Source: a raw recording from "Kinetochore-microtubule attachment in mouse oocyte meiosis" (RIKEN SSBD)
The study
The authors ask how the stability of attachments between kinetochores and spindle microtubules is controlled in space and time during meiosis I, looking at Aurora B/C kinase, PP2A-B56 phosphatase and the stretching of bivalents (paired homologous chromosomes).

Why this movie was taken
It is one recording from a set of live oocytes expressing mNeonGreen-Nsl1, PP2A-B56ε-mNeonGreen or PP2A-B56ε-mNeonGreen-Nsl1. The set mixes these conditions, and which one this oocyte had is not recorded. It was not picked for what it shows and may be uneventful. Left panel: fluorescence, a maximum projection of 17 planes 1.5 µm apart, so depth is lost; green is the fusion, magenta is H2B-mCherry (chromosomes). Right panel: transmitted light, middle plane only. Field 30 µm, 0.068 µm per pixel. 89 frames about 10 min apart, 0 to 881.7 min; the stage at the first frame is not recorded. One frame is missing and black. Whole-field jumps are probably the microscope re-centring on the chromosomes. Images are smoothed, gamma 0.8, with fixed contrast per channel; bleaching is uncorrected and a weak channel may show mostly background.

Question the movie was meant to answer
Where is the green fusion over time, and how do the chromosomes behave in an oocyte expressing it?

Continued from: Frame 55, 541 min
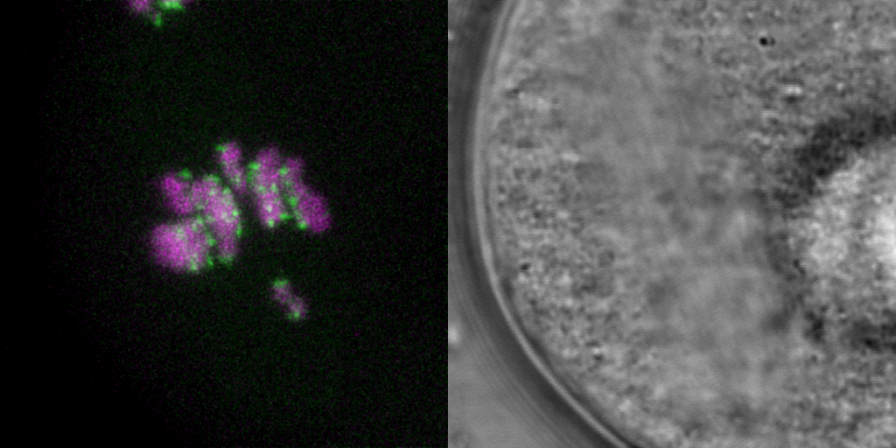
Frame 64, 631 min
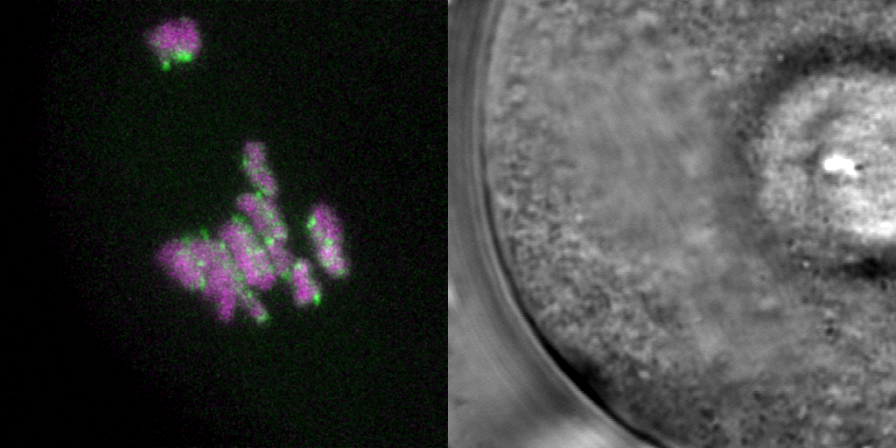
The egg's spindle probably now holds nearly all dyads under opposing pulls, but still fails to gather them into a metaphase II plate. By 561-571 min the dyads lie mostly parallel, many with fusion foci at opposite ends. Their shared axis later tilts together, as expected if the spindle or whole egg rotates. The fusion keeps accumulating across whole chromosome arms, while its foci stay distinguishable.

The small outlier comes apart at 551 min into two H2B bodies about 2 µm apart, each with fusion, and one touches the set's edge by 561 min while the other trails just outside. It was therefore probably a pair of sister chromatids that had lost cohesion, or a dyad stretched until its link fell below detection. Another slim dyad, probably the same one throughout, stays at the opposite edge with foci mostly 2.5-3 µm apart: tension again does not ensure centring. The set grows from about 9 to 12 µm along the axis and remains 12-13 µm wide; by 631 min one body at its side stands apart.

The distant chromatin is two bodies at 581 min, later a single clump, through gathering or overlap. Its strongest foci face the set, yet it stays about 14-15 µm from the set's centre. Unlike the earlier outlier, inward-facing foci bring no approach, so it may be unattached or beyond the spindle.

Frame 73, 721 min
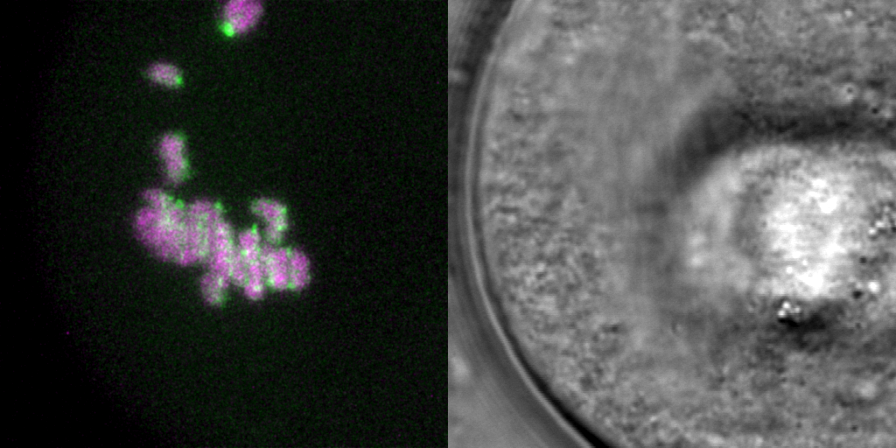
The egg's meiosis II spindle still holds its dyads in staggered tiers, about 9 µm deep along their axis, through 701 min; the body standing apart rejoins by 641 min. At 721 min they overlap into a slightly more crowded band about 4–5 µm thick in its core, with one dyad protruding from each face. The set's projected area falls only from about 75 to 67 µm² and its overall depth hardly changes, so a small turn of the spindle could produce this view. It is a hint of plate formation, seen in one frame, not an established metaphase plate. Many dyads keep fusion foci at opposite ends, so opposing pulls probably persist.

The slim dyad instead drifts about 2 µm clear of the set by 681 min, and remains just outside it.

The distant clump shows two lobes at 661–691 min, so it was probably never fused. By 711 min the smaller body lies separately on the clump's set-facing side, and by 721 min, about 2 µm long with its main focus at one end, it is between clump and slim dyad. It is probably a single chromosome or chromatid that left the clump. The clump itself stays 14–16 µm from the set's centre despite its set-facing foci.

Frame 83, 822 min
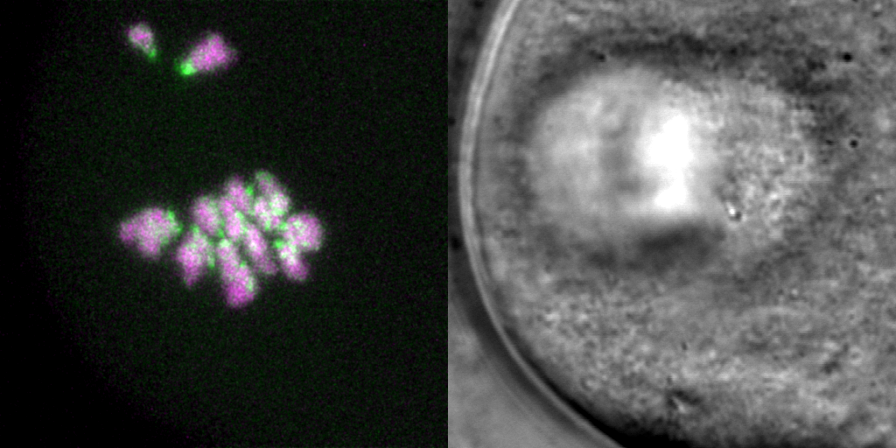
The egg's meiosis II spindle has no flat plate, although most dyads still look bioriented. By 741 min the dyads stand in two staggered tiers, parallel, with fusion foci at both ends, and the set is again about 9 µm deep. The narrower band at 721 min was therefore brief, or partly a matter of viewing angle. The bright, out-of-focus body in transmitted light, present inside this cell since the first hour and probably an injected oil droplet or vacuole, slides about 10 µm toward the egg's edge. Rotation of the egg could do this, but so could drift of the body through the cytoplasm. Sisters remain unsegregated, consistent with metaphase II arrest. The fusion now covers whole chromosome arms strongly as well as kinetochores.

The slim dyad finally joins the set's margin by 792 min. The small body nears it by 751 min, then retreats until it lies about 15 µm from the set's centre, close to the clump. The clump itself moves from about 15 to 12.5 µm away, its brightest focus leading. Both bodies now point their foci toward the space between them and the set, perhaps at a spindle pole there. One-sided attachment now seems likelier than none for the clump.

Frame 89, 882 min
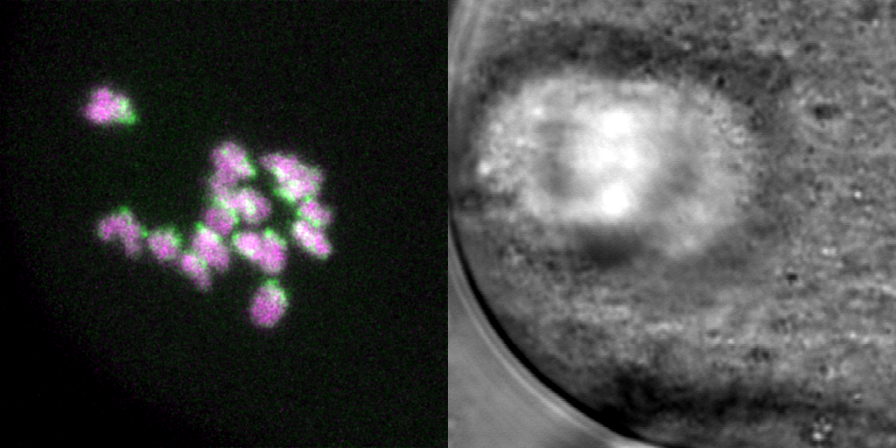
The egg's meiosis II spindle is losing its tight chromosome arrangement rather than starting anaphase. At 832 min the dyads still stand in parallel tiers, but from 842 min gaps open, and the main set loosens from about 14 × 9 to 16 × 12 µm. Many dyads now look rounder, with less clearly paired end foci. Opposing pulls may have weakened, or a rotating spindle may be seen more obliquely; the inclusion still sliding toward the egg's edge is only weak evidence for rotation.

Rotation alone explains less well the rounded body that detaches by 852 min and stays apart, its foci facing the set, suggesting one-sided attachment. At the opposite margin, a V-shaped body carries foci near its apex, as expected of a telocentric dyad with splayed arms.

The small body and clump close together by 862 min, then overlap, their foci clustered at one end. This suits a shared microtubule focus, though they remain about 12 to 15 µm from the set's centre.

The fusion ends bound both to kinetochores and, more diffusely, along whole chromosomes: its signal across the chromatin is about six times that at 401 min, having now levelled off, although H2B-mCherry is only about a third brighter. No stable plate has formed, and the construct remains unidentified.

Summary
Spindle microtubules probably pull on kinetochores to orient bivalents, and loss of cohesion then lets the homologues part. The fusion flooded the nucleus at 10 min and the germinal vesicle broke down between 10 and 20 min. Compacting bivalents then individualised, spread outward until about 80 min and increasingly stretched from 80-130 min. By 271 min most lay parallel with fusion foci at opposite tips, but in staggered tiers. Anaphase I came between 321 and 331 min, about 5 h after breakdown, with lagging chromosomes. A deep furrow then made a large polar body.

The egg rebuilt a probable spindle without reforming a nucleus. Its dyads scattered, regathered by 511 min into staggered tiers that never became a lasting plate, and loosened after 842 min, with sisters in the main set unsegregated. One stray body split into two at 551 min, probably separated chromatids. Meanwhile the fusion spread along whole chromosomes.

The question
The movie answers partly. Location is clear: the fusion marks probable clustered centromeres at 0 min, then kinetochores on separate bivalents (130 min), at stretched tips (271 min) and on dyads (511 min). It also accumulates at the midzone and midbody from 341-401 min. From about 450 min it builds up across the chromatin, about sixfold between 401 and 882 min, with little change in H2B-mCherry, while kinetochore foci remain.

Three sibling oocytes, also of unrecorded construct, help. One has bright kinetochores but no midzone signal and little chromatin build-up, and divides about 7.5 h after breakdown. One has a bright midbody but faint kinetochores. The third, like this one, has kinetochores, midzone and chromatin build-up, and divides early, at about 4.5 h. This oocyte therefore most resembles a PP2A-B56ε fusion tethered through Nsl1, but that is an inference from behaviour.

Chromosome behaviour is also visible: most bivalents stretch and outliers return (240-291 min), but no flat plate precedes anaphase (321-331 min). The late-dividing sibling also enters anaphase with staggered bivalents, so staggering alone is not an effect of the fusion. With microtubules unlabelled, attachment stability cannot be judged.

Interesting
1. The fusion moves to the midzone at anaphase and later coats meiosis II chromosomes. PP2A-B56 works with KIF4A at the somatic central spindle [PMC7108865] and binds RepoMan on chromosomes under CDK1 control [PMC4703885]; either could explain part of this. I am confident of both relocations, less of the causes. Compare the three constructs, with tubulin and PRC1 labelled, and a B56 mutant that cannot bind its partners.

2. Anaphase begins early, and the furrow is deep. Early checkpoint satisfaction, before the spindle migrated, could explain both; in other mouse oocytes, blunted spindle movement after anaphase onset leads to deep furrows [PMC7341875]. I am fairly sure of the timing, but the link is a guess. Image Mad2, tubulin and the whole cortex, then test whether delaying anaphase restores migration and a small polar body.

3. A few chromosomes stay about 12-16 µm from the egg's main set for hours, their foci eventually clustered. Strays also occur in the similar sibling, but were not seen in the late-dividing one. They may sit at a spindle pole or on a separate microtubule focus; confidence is low. Label microtubules and pericentrin, check cold-stable attachments, and trace laggards from anaphase I to see whether these are their descendants.

